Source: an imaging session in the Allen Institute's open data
# A 5 Hz rhythm and a thin sheet of fast-motion cells in mouse visual cortex

When this mouse sat still and a grating appeared, the upper layers of its primary visual cortex (V1) did not, on balance, become more active. They paused. On about half of trials they then began to pulse, nearly all neurons together, about five times a second.

The fastest gratings revealed a second surprise. They suppressed three quarters of the neurons while strongly exciting a small group packed around 240 µm below the surface. The two phenomena are linked: during these gratings the fast-motion cells stay weak while the cortex pulses, and reach full strength when the pulsing stops.

## The circuit and the experiment

V1 receives signals from the eye through the thalamus, mainly in layer 4 and deep layer 3. Layers 2 and 3 combine them and send the result to other cortical areas. Layer 1, at the surface, holds a sparse population of inhibitory neurons. Throughout the circuit, excitation recruits inhibition, so a stimulus can lower a cell's activity as well as raise it.

The mouse, a male of nearly six months from the Allen Institute's open data, expressed the calcium indicator jGCaMP8s in both excitatory and inhibitory neurons. The indicator was tethered to ribosomes to concentrate it in cell bodies. Two-photon imaging followed 2,576 neurons, after removal of likely duplicates, in eight planes from 42 to 322 µm deep, each 400 µm square. Each plane was sampled 9.5 times a second. The planes were scanned in four staggered pairs, so the population was sampled 38 times a second, fast enough to resolve a 5 Hz rhythm. Activity is given as percentage change in fluorescence (ΔF/F).

The mouse had no task. Over an hour it saw 1,094 drifting gratings, each lasting two seconds and followed by one second of grey, moving in one of eight directions. Blocks that varied contrast (5–80%, drifting at 1 Hz) alternated with blocks that varied drift rate (1–15 Hz, at 80% contrast). Six minutes of grey divided the session. The mouse ran about 9% of the time, and results refer to stillness unless stated.

The familiar properties of V1 were present. Some grating raised activity by more than 10% ΔF/F in 59% of neurons. The population's activity identified the direction of every grating when that trial was held out, even at 5% contrast. Depending on the measure, a fifth to a third of the cells that responded strongly in the contrast blocks preferred 5% or 10% contrast, in line with the low-contrast preference reported in layer 2/3 by Millman and colleagues (2020).

## 1. Gratings set the whole population pulsing

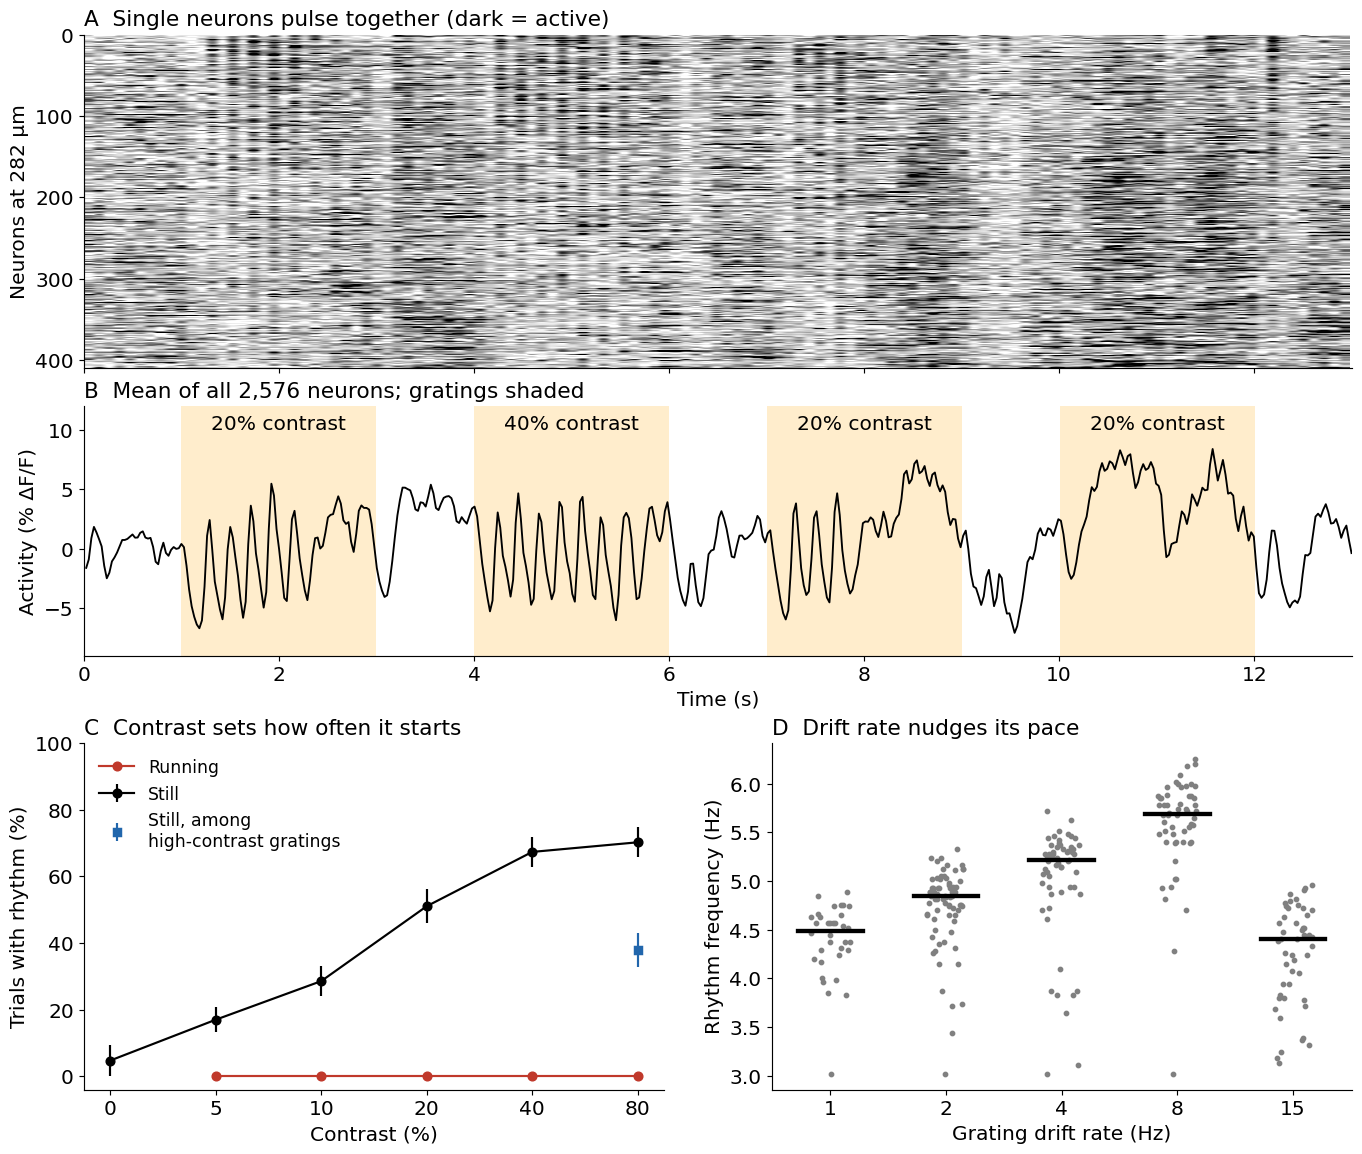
Panels A and B show four successive gratings, three of which set off the rhythm. A grating first produced a pause, deepest about 175 ms after onset at high contrast and 255 ms after onset at the lowest contrast. A rebound followed some 130 ms later, and often the cycle repeated.

The session held 698 bouts, counting any oscillation that exceeded 4% ΔF/F from trough to peak for at least 0.6 s. A typical bout lasted 1.1 s and swung the population mean by 7.6%. Bouts accompanied 52% of the 976 gratings seen while still, or 44–61% with stricter or looser thresholds. Nearly half began at grating onset, 13% when the grating vanished, and most of the rest partway through it. They filled 28% of still time during the grating blocks, but only 1.3% during the long grey period.

Participation was almost universal, though not every cell need join every cycle. Averaged over bouts, 96% of neurons followed the rhythm in step with the population, even after all the fluorescence surrounding each cell was subtracted. No appreciable group pulsed in opposite phase.

Breathing or brain movement is an unlikely source. Movement should brighten some cells and dim others, whereas these brightened together. Small bright specks in layer 1 showed no modulation beyond their surroundings, although cell bodies in the same plane did.

Recordings of membrane voltage have shown that visual stimuli evoke 3–5 Hz oscillations in mouse V1 (Einstein and colleagues, 2017), and that familiarity with a stimulus promotes them (Gao and colleagues, 2021). This is probably the same phenomenon, seen in thousands of cells at once. A likely mechanism is a cycle of shared inhibition and rebound. Other work implicates either the loop between thalamus and cortex (Nestvogel and McCormick, 2022) or recurrent connections within cortex. This session cannot choose between them.

## 2. Contrast sets the odds of the rhythm, and drift rate nudges its pace

The chance of a bout rose from 17% of trials at 5% contrast to 70% at 80% contrast (panel C above). Swings large enough to count as bouts were the same size at both extremes, about 8% from trough to peak. The stimulus seems to sustain the rhythm as well as start it. Bouts lasted about 0.9 s at the lowest contrast and 1.5 s at the highest, where pulsing was twice as common late in the grating as at its start.

The rhythm did not copy the flicker of the passing bars, but it was not indifferent to it (panel D). Gratings drifting at 1, 2, 4 and 8 Hz produced rhythms of 4.5, 4.8, 5.2 and 5.7 Hz. Each doubling of drift rate added about 0.4 Hz. At 15 Hz the trend broke and the rhythm fell back to 4.4 Hz. Both halves of the session gave these values to within about 0.2 Hz. Contrast had a smaller effect on pace, from 4.2 Hz at the lowest to 4.6 Hz at the highest.

This suggests an oscillator with its own natural period, which its input can shift. One guess is that stronger sustained drive ends each pause sooner, and that 15 Hz is too fast for many of the inputs that supply this drive.

## 3. Fast motion suppresses most neurons

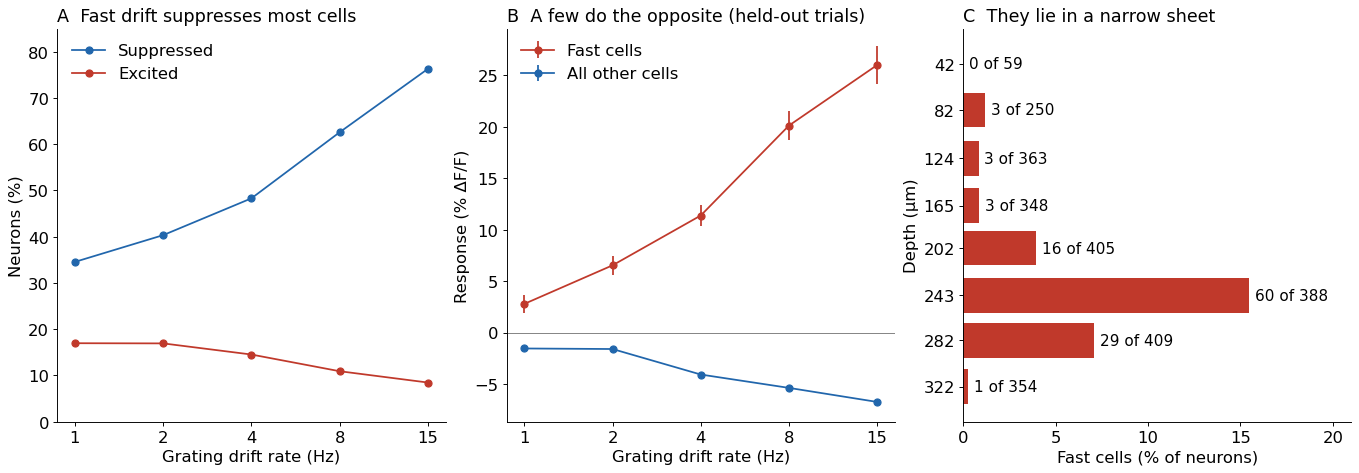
Averaged over directions, a high-contrast grating drifting at 1 Hz suppressed 35% of neurons below their preceding level and excited 17%. At 15 Hz it suppressed 76% and excited only 8.5% (panel A). In these blocks, activity rebounded after each fast grating and raised the starting level for the next. In the contrast blocks the same 1 Hz grating suppressed 21% and excited 26%.

Population firing, as inferred from calcium, was about 80% of its level in the long grey period during slow high-contrast gratings and 45% during the fastest. For this patch of cortex in a still mouse, a blank screen was the busier condition.

The exact fraction depends on the measure, but the suppression does not disappear. At 15 Hz it involved 66% of cells when compared with blank trials, 62% after full subtraction of surrounding fluorescence, and 48% when judged from inferred firing.

Millman and colleagues found that slow, high-contrast gratings often suppressed one inhibitory class, the VIP cells, but rarely other types. Here, such gratings pushed 27–28% of all neurons below their blank-trial level, far too many to be VIP cells alone. Their statistical test was stricter, and a sensitive indicator may also reveal low ongoing firing, and hence its loss, that older indicators missed.

The probable cause of the suppression is that fast gratings still recruit broad inhibition while giving most cells little excitation. Withdrawal of ongoing excitatory input could also contribute.

## 4. The cells that prefer fast motion lie in a narrow sheet

Against this background, 115 neurons (4.5%) were reliably excited by 15 Hz gratings, by more than 10% ΔF/F averaged over directions. Call them fast cells, although they form the upper end of a continuum. At this drift rate the bars sweep across the visual field at 375 degrees per second.

Cells picked by this rule in one block kept their preference in the other, where their response climbed from 3% at 1 Hz to 26% at 15 Hz (panel B above). It was still rising at the highest rate tested. Fast cells also responded early, about 40 ms after the onset of high-contrast gratings, before the general pause. They preferred particular orientations about as sharply as cells picked by the same rule with 1 Hz gratings (0.53 against 0.54 on a scale from 0 to 1).

Their depth was strikingly restricted (panel C). They made up 15% of neurons at 243 µm, 7% at 282 µm and 4% at 202 µm. Just outside this band they nearly vanished, with 3 of 348 cells at 165 µm and 1 of 354 at 322 µm. The three planes of the band held 105 of the 115. Within the sheet, fast cells were mixed among suppressed neighbours and only weakly clustered.

Responsiveness is known to increase with depth in mouse V1 (O'Herron and colleagues, 2020), and the 243 µm plane was the most responsive here. That does not explain the sheet. Among cells driven by any grating, 43% at that depth responded to at least one 15 Hz direction, against 3–6% at 124, 165 and 322 µm. Nor were the signals borrowed from surrounding tissue, which typically dimmed while fast cells brightened.

The band probably lies in deep layer 3, near the border of layer 4, although no marker confirmed this. Its thinness and early response suggest a thalamic channel for rapid change that ends at this depth, or a distinct cell type that lives there. Both are guesses.

## 5. Fast cells reach full strength only when the rhythm stops

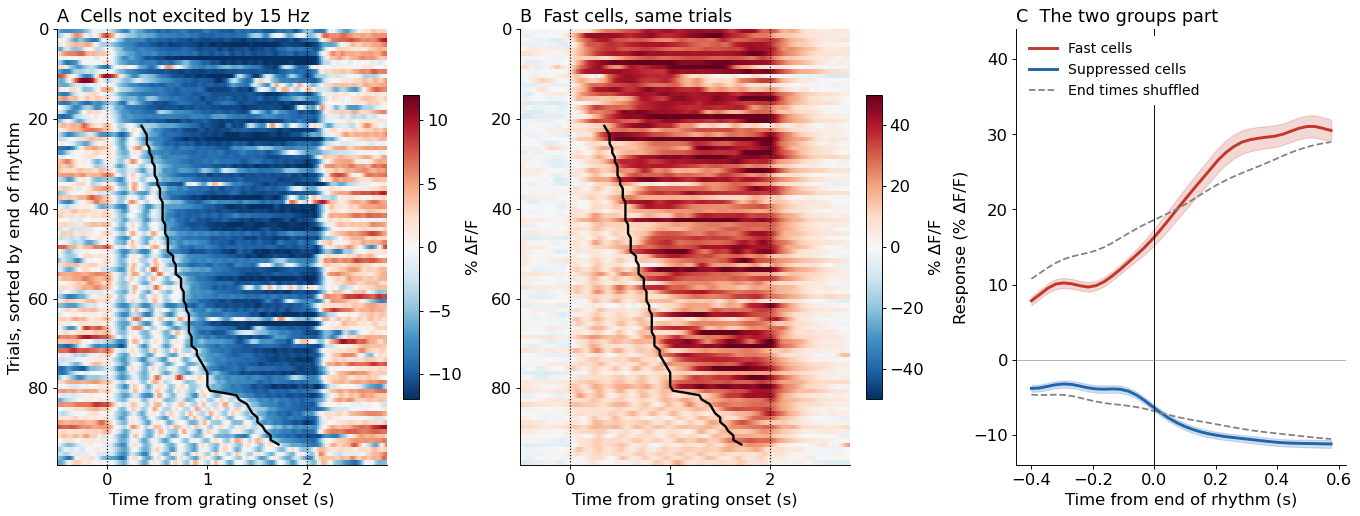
Averaged over trials, fast cells seem to build up slowly during a 15 Hz grating. Single trials show that much of this ramp is a step occurring at different times. Panels A and B show the same 97 trials, with a black line marking the end of the rhythm as measured in other cells. It typically ended 0.6 s after onset, but sometimes never began and sometimes lasted throughout.

As the rhythm ended, the population split within a few tenths of a second (panel C). Fast cells rose from 11% to 27% ΔF/F, while suppressed cells sank from −4% to −10%. This rise of 16 points compares with 9 expected from elapsed time alone, and it exceeded all 200 shuffles of the end times. At a fixed moment, 0.5–0.9 s after onset, fast cells responded at 10% if the cortex was pulsing and 32% if it was not. The difference held for all eight directions. It was much smaller with 8 Hz gratings, at 17% against 22%.

The circuit thus appears to have two responses to the same stimulus. In one, nearly all cells share a rhythm. In the other, a few are steadily active and the rest are held down. The recording cannot show which change comes first. Repeated pauses may stop fast cells from sustaining their firing, fast cells may recruit steady inhibition that extinguishes the rhythm, or a shift in arousal or thalamic input may do both.

The rhythm is not a general block on vision. For gratings drifting at 4 Hz or slower, it reduced the tuned signal, meaning the difference between cells preferring the shown direction and those preferring a perpendicular one, by only 11%. A random set of 100 neurons identified direction on 98% of these trials with or without the rhythm, although so easy a test could hide a small cost.

## 6. Running abolishes the rhythm and reverses the net response to slower gratings

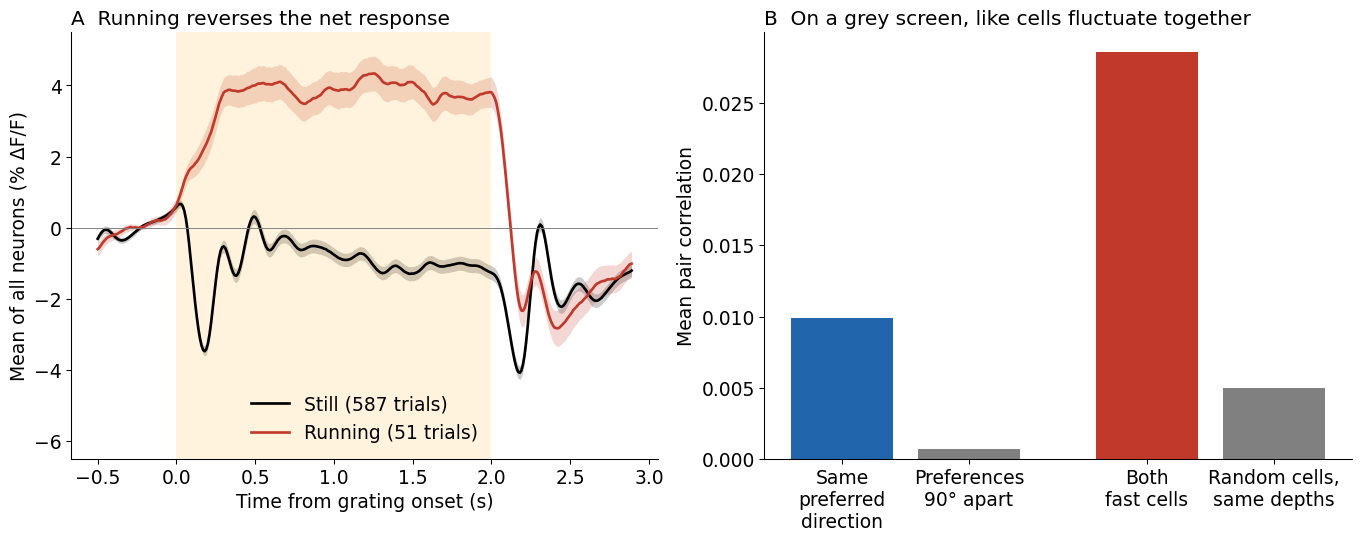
None of the 83 gratings seen during running produced a bout. The opening pause also disappeared from the average (panel A, gratings of at least 20% contrast drifting at 1–4 Hz). For matched gratings, the mean response was −1.4% ΔF/F in stillness and +3.9% in running, and it was higher during running for 30 of 31 stimuli. The still response was near zero in the contrast blocks, where the starting level was lower, but the reversal also held when measured against the long grey period.

The tuned signal was 34% larger than on still trials without the rhythm, so running does more than remove the pulsing. The fastest gratings remained suppressive, at −2.3% over nine running trials, while fast cells reached 48%.

Running did not simply excite the cortex. On the grey screen it lowered activity in 36% of neurons below layer 1 and raised it in 11%. Layer 1 leaned the other way, with 26 of 59 cells rising and 8 falling. These figures rest on only 40 s of running, but cells behaved similarly in the gaps between gratings (correlation 0.74).

Running therefore lowered the background while strengthening visual responses. Running is known to activate VIP cells, which release other neurons from inhibition, and that could supply the gain. Arousal could also move the thalamus out of its rhythmic mode. Pupil size was unavailable, so movement and arousal cannot be separated. Earlier studies found similar oscillations to be stronger in still mice but present during high arousal and movement, so the complete loss here is notable.

## 7. Without a stimulus, the same groups are faintly visible

Two thirds of neurons were more active during the long grey period than during the average grating of 40–80% contrast. Fast cells were an exception, with a median grey-screen activity of 0.8% ΔF/F against 6.6% for other cells at their depths.

Spontaneous fluctuations were only weakly shared, with a mean correlation of 0.03 between cells, but they carried a trace of visual preference (panel B above). With the population-wide fluctuation set aside, cells preferring the same direction correlated at 0.010, and cells with perpendicular preferences at 0.001. Fast cells correlated with each other at 0.029, against 0.005 for random cells from the same depths. All these pairs were more than 30 µm apart sideways, making optical overlap unlikely. Shared input or preferential connections probably bind the fast cells into a loose group even when nothing moves.

Few neurons stood outside the circuit's visual behaviour. Of the 1,063 that no grating drove strongly, 89% were suppressed by 15 Hz motion, or two thirds after full subtraction of surrounding fluorescence. Even with that subtraction, only about 6% of all neurons responded no differently to different gratings, though in layer 1 about a fifth did so. A cell that looks unresponsive here is usually one whose response is a decrease.

## 8. The odds of the rhythm shift with context, while tuned responses hold steady

The same grating, 80% contrast at 1 Hz, appeared in both kinds of block. It set off the rhythm on 70% of trials when mixed with fainter gratings, but on only 38% when mixed with other high-contrast gratings at various drift rates. The drop appeared in both halves of the session, from 63% to 31% and from 77% to 47%. It remained among trials more than a minute after any running.

Slow contrast adaptation is one guess at the cause. However, gratings drifting at 2–8 Hz still set off the rhythm on 65% of trials in the high-contrast blocks, and a recent run of strong gratings did not lower the odds within the contrast blocks. Exposure to fast motion may matter instead.

The odds also changed over the hour, mainly for faint gratings. At 20% contrast or more, they rose from 56% to 64% between halves, but were 62% in both once trials soon after running were excluded. At 5–10% contrast they rose from 14% to 35%, and running did not explain it. Faint gratings set off the rhythm on 12 of 15 trials in the two minutes after the long grey period, but on only 3 of 27 late in that block. This looks more like a passing change of state than lasting learning.

Tuned responses were far steadier. Within gratings without the rhythm, the tuned signal grew from 17% to 22% ΔF/F, partly perhaps through calcium accumulation. Repeating a direction on successive trials did not measurably reduce it. Across the four blocks it stood at 0.93, 1.00, 1.07 and 1.00 times its session average.

## How far this reaches

These results come from one patch of cortex in one mouse, with excitatory and inhibitory cells unidentified. The animal's earlier exposure to gratings is unknown, so the rhythm cannot be attributed to familiarity. Some indicator-expressing mouse lines show abnormal synchronous activity (Steinmetz and colleagues, 2017). The dataset's screen for epileptiform events was negative, and this rhythm depended closely on stimulus and behaviour, but an influence of the transgene on its strength cannot be excluded.

Within those limits, the session shows that a grating does not evoke one fixed response in V1. A fast grating can produce a shared rhythm or sparse activity amid broad suppression, and a slow one can produce the rhythm or net excitation, depending on the state of the circuit and the animal.

